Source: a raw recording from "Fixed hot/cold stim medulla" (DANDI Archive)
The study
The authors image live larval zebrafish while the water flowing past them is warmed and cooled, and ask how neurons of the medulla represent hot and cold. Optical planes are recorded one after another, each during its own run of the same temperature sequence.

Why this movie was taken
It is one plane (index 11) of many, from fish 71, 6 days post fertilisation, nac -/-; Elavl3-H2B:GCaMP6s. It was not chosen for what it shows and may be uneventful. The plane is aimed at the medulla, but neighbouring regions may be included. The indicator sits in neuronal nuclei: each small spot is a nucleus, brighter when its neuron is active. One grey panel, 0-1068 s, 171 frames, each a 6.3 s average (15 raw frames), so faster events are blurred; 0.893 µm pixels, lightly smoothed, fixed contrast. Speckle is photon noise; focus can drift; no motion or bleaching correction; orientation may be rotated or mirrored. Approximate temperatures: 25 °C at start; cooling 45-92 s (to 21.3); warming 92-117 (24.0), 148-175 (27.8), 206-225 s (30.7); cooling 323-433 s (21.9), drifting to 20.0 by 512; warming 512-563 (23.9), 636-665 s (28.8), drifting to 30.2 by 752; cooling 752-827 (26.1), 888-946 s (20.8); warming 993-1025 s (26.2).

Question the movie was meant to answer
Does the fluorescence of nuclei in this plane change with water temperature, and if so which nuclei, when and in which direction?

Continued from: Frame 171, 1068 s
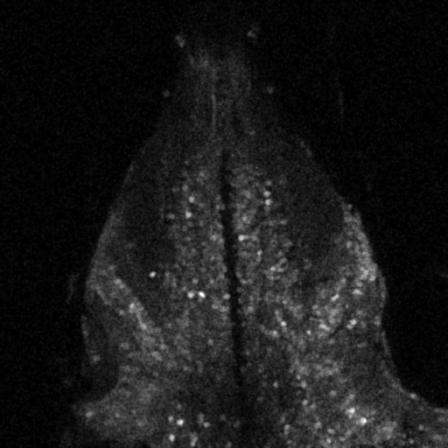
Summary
Skin thermosensory input is known from other work to drive hindbrain circuits that adjust swimming. Here, nuclear GCaMP6s reports those neurons' activity, seconds late, in columns beside the midline cleft and in lateral bands. Broad rises came in every cooling: 82-94, 346-415, 785-830 and 936-980 s, late in the first and last ramps. Two nuclei facing each other across the cleft lit up in all four. Prolonged heat (264-314 s) recruited little. A few cells followed temperature level across repeats. Brief surges also arose at steady or slowly changing temperature (201, 452, 609, 967 and 1055 s) and during warming (547 s), probably with arousal or attempted swimming, though no behaviour was recorded. The tissue moved with temperature: each warming brought one ring-bearing layer into focus, and plateaus or cooling took it away. Another plane from this larva shows closely similar timing, and one from another larva similar temperature-linked changes.

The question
The movie answers this partly. Fluorescence does change with temperature, and some nuclei can be matched across repeats. The best cooling candidates are the two nuclei flanking the cleft. They respond 10-50 s into each cooling while neighbouring structures hold, but also join surges, and fade in steady cold by 502-515 and 993 s. The best warm candidates are an outer-edge lateral-band nucleus and the elongated nucleus of the lateral-edge string, bright at 170-251 and 679-710 s but mostly dim at 24-26 °C. Two cleft nuclei do the opposite: the more caudal is bright in mild warmth and dark in heat (188-251, 647-716 s), and the other is dim near 30 °C and bright in cool water. A lateral-band cluster is also brighter in cool water. Because focus follows temperature, slow depth drift is not fully excluded for any of them, so none is confirmed.

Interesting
First, the bursts at 609 and 1055 s are repeats of one pattern: the same dense group on one side, without an equal across the midline, then the same pair, 46 and 30 s after warming ended. This could be a turn-biased motor state made likelier by recent warming. I am confident that calcium rose in the same cells, less so about its cause. Tail or motor-nerve recording with fast volumetric imaging would test it.

Second, the lateral-edge string is seen only when warming moves its layer into focus. Different nuclei in it light up in mild warmth (591, 1030-1043 s) and in heat (170-251, 679-710 s). They could divide the warm range between them, or the plane could sample slightly different depths. Confidence is low; focus-locked imaging with randomised repeated steps would separate these.

Third, the nuclei flanking the cleft repeat in four coolings, with delays of about 10 s from hot water at 323 s and 33-48 s in the other ramps. They may sense falling temperature, with different thresholds, or join a cold-induced arousal state. The row at one column's edge, by contrast, is bright both near 30 °C (264 s) and in the cold (924 s), so it may fire tonically or be indicator-rich. Confidence is moderate; a red nuclear reference and cooling steps of varied size and speed would distinguish these.

